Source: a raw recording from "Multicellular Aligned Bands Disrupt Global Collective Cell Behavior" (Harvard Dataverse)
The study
The authors confine primary pig aortic valve interstitial cells to circular collagen islands, nominally 400 µm across, printed on polyacrylamide gels of about 20 kPa, and study their collective behaviour. The cell type is inferred from the paper; files are unlabelled.

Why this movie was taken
It is one of many untreated islands imaged about daily on culture days 1-4, in standard medium (DMEM, 10% FBS). Grey is 10x phase contrast, about 1 µm per pixel (inferred). The four frames are at 0, 27.5, 50.8 and 80.1 h; the first is about 24 h after seeding. Medium was changed every 48 h and a caspase dye (not shown) was added before imaging. Single cells cannot be followed between frames. The island was relocated and cropped each day, so focus, contrast and position vary. The black margin is outside the camera field and cuts off part of the island. Each frame was divided by its smoothed background, then given one fixed contrast.

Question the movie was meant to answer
How do the coverage, shape and arrangement of cells confined to a circular island compare from day to day?

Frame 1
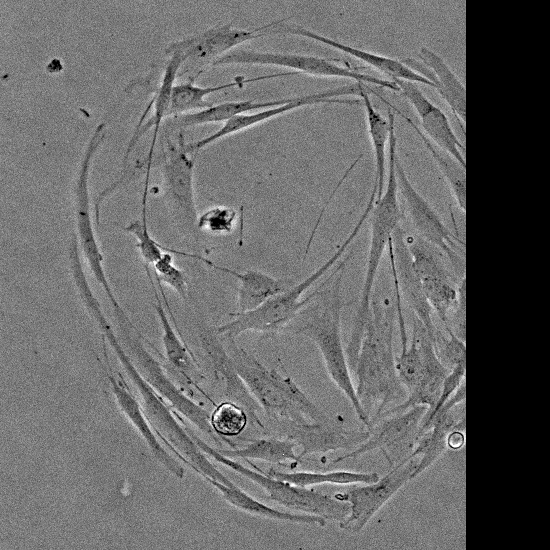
Valve interstitial cells are the fibroblast-like cells of the heart valve leaflet. They hold collagen through integrins, pull on it with actomyosin stress fibres, and join neighbours by cell-cell contacts. Here the printed collagen disc gives them an adhesive patch, while the surrounding bare polyacrylamide offers little to grip, so spreading, migration and division are confined. In other confined fibroblast-like cultures, edge cells tend to lie along the boundary, and crowding strengthens alignment between neighbours. The daily images ask how coverage, outline and arrangement change as these cells proliferate, move and pull on a gel of about 20 kPa.

About a day after seeding, the cells have attached and spread but not filled the disc. Long spindle cells already bend along the rim, several side by side, so the edge is probably guiding their polarity. Inside, broader, flatter cells and spindles point in mixed directions around a large gap bare of cell bodies, bordered by elongated cells and crossed only by a fine strand, possibly a thin process or retraction fibre. One rounded, refractile cell near the lower rim could be dividing, dying or loosely attached; phase contrast alone cannot say. Part of the island lies outside the camera field, so total coverage cannot be judged.

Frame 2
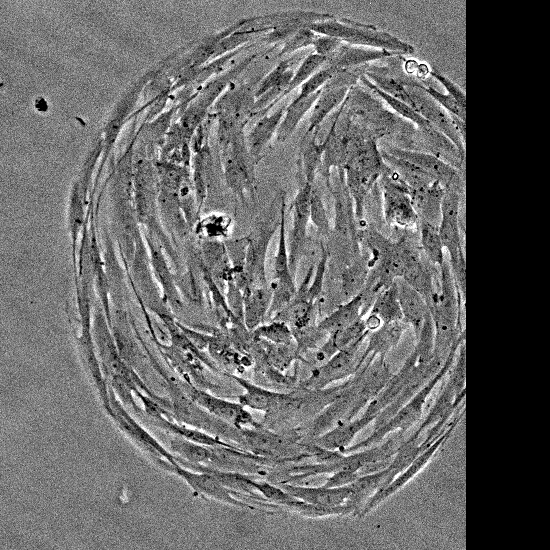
The valve cells have nearly filled the visible disc and now form a crowded, mostly continuous sheet. The large central gap has shrunk from roughly 15,000 to under 3,000 square µm, leaving a smooth area above the centre, either bare or covered by a very thin cell, plus slits between neighbours. Many more cell bodies are packed in, so division in serum probably contributed, along with spreading and migration, perhaps including cells from the unseen part of the island.

Order has grown inward from the rim. Slender cells now wrap the edge in several concentric layers. The innermost cells are short but already lean along a common axis, with a broad mixed zone between. A circular rim cannot impose one direction at the centre, so this axis probably comes from neighbours aligning with one another. Where it meets the rim layers, cells converge at two mismatches, one near the upper rim and one well inside the lower rim. Two such half-integer nematic defects (points where alignment cannot be continuous) are what spindle cells in a disc are known to form (PMC8767198).

The outline is smoother. Near the bottom the edge has drawn in about 20 µm from ground a broad cell held at 0 h, and no cells spread onto the bare gel, so adhesive confinement is holding.

The large rounded cell is no longer recognisable and its fate is unknown. Two small refractile bodies at the upper rim could be daughters or dying cells.

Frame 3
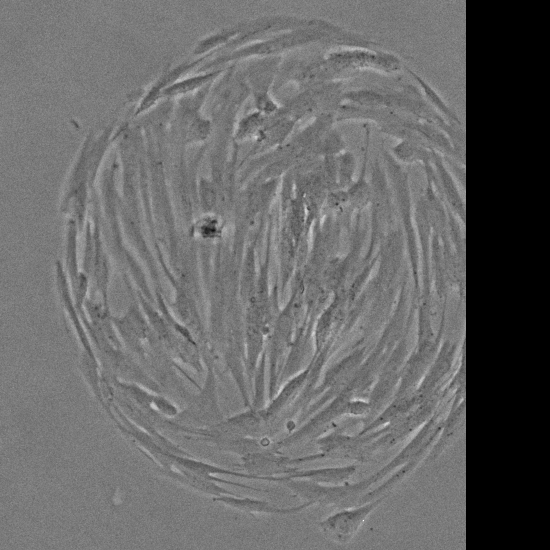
The valve cells have all but closed the sheet and strengthened the shared direction of the interior. The smooth patch above the centre is now crossed by cells, and the short central groups have given way to long spindles running roughly parallel through the middle. They keep nearly the axis the centre had a day earlier, but the aligned zone is wider and more uniform. Division, migration and contact-guided realignment could all contribute; daily images cannot separate them.

As the parallel core lengthened, its lower mismatch moved outward by very roughly 80 µm. The central cells now converge into a V near the lower rim, where they meet cells that still follow the edge, and a second mismatch remains near the upper rim. Two half-integer defects pushed toward opposite ends of a parallel core fit elongated cells aligning with both a circular boundary and one another. Known actomyosin contractility suggests stress may be uneven at such points, but no force is measured.

One broad cell bulges about 20 µm past the lower edge of the previous day. It lies on almost the same ground a broad cell occupied at 0 h, so this is probably re-occupation of adhesive surface rather than escape onto bare gel. The upper-rim refractile pair is gone, fate unknown. Softer contrast prevents comparing cell granularity.

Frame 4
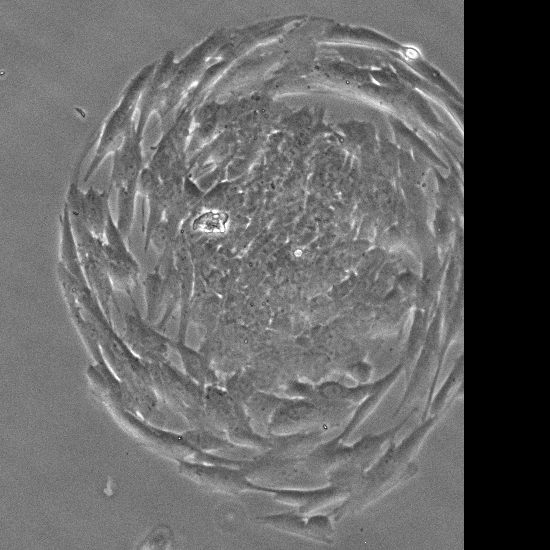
The valve cells have reorganised into two zones: a crowded core and a surrounding band of elongated cells following the rim. The long parallel spindles and their V-shaped mismatch near the lower rim are no longer recognisable, so that central order did not last. The core is now a mottled patch with short, irregular boundaries. Only a weak lean remains in its middle, about 30 degrees off the previous day's axis. Focus differs on this visit and may exaggerate the texture, but three other untreated islands imaged on the same schedule kept a strong shared core direction, so imaging is unlikely to explain the loss.

Continued division probably packed the core, perhaps with overlapping layers, while the boundary kept orienting the outer cells. A contractile shift to compact shapes is another possibility: confined rat embryonic fibroblasts turn from spindle to compact, although there the rim cells become radial (PMC8478414), whereas here they still follow the edge. Smooth strips, thinly covered or bare, separate much of the core's upper edge from the band, and smooth windows separate some outer cells, so the nearly closed sheet may have partly reopened.

Cells still occupy the lower projection, no farther out than about where cells reached at 0 h, so confinement is holding. A refractile body at the upper rim could be a dividing or dying cell.

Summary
Valve interstitial cells grip a printed collagen disc, pull through actomyosin and align with edges and neighbours; the bare gel confines them. At 0 h, a day after seeding, spindle cells already curved along the rim around a large open interior with mixed orientations. By 27 h the cells had nearly filled the visible disc, probably through division, spreading and migration; concentric layers wrapped the edge and short cells at the centre already leaned along one axis. At about 51 h (the frame labelled 53 h) the sheet was essentially closed. Long cells ran roughly parallel through the middle on nearly that same axis, and their lower mismatch with the rim-following cells had moved outward to form a V near the lower edge. By 80 h that order was largely gone: a mottled core of short, irregular outlines lay inside a band of elongated cells, with smooth, thinly covered or bare strips between and within them. Crowding, overlap or contraction could explain the core, but neither cell number nor force was measured. Cells projecting at the lower rim at 51 and 80 h reached no more than a few µm beyond where cells already stood at 0 h, so confinement held.

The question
This movie answers it partly. Coverage rose sharply from 0 to 27 h, was nearly complete at 51 h, and may have fallen locally by 80 h, where smooth windows appear. The outline became a smoother, rounder arc by 27 h, drawing in about 20 µm near the bottom, and stayed broadly circular; the later projections there re-occupied ground held at 0 h. Rim alignment persisted in all four frames at similar strength. The interior went from sparse and mixed (0 h), to crowded short cells with a central axis emerging (27 h), to long parallel spindles (51 h), to a core with only a weak shared lean (80 h). Three other untreated islands kept a strong core direction at 80 h, so the final loss is not general. The cut-off side, varying focus and daily sampling prevent measuring total coverage or naming mechanisms.

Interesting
First, rim cells curved along the boundary at 0 h, before the interior filled. Edge guidance may therefore need little crowding. I am fairly confident of the pattern, less of the cause. Test: seed at several densities and track early orientation live, with and without myosin inhibition.

Second, the central axis and two mismatches with the rim were present by 27 h, strengthened by 51 h and lost by 80 h. Two half-integer defects are expected for spindle cells in a disc (PMC8767198), and the core that later replaced them may have become multilayered. I am confident the arrangement changed, less sure of the exact defect positions, and unsure about layering. Test: image nuclei and actin live, map orientation, and take confocal depth stacks.

Third, smooth strips separate the 80 h core from much of its upper band. The core may have contracted or partly detached, or very thin cells may cover the strips; confidence is low. Test: membrane, cadherin and collagen labelling with traction microscopy, plus myosin inhibition between 51 and 80 h.

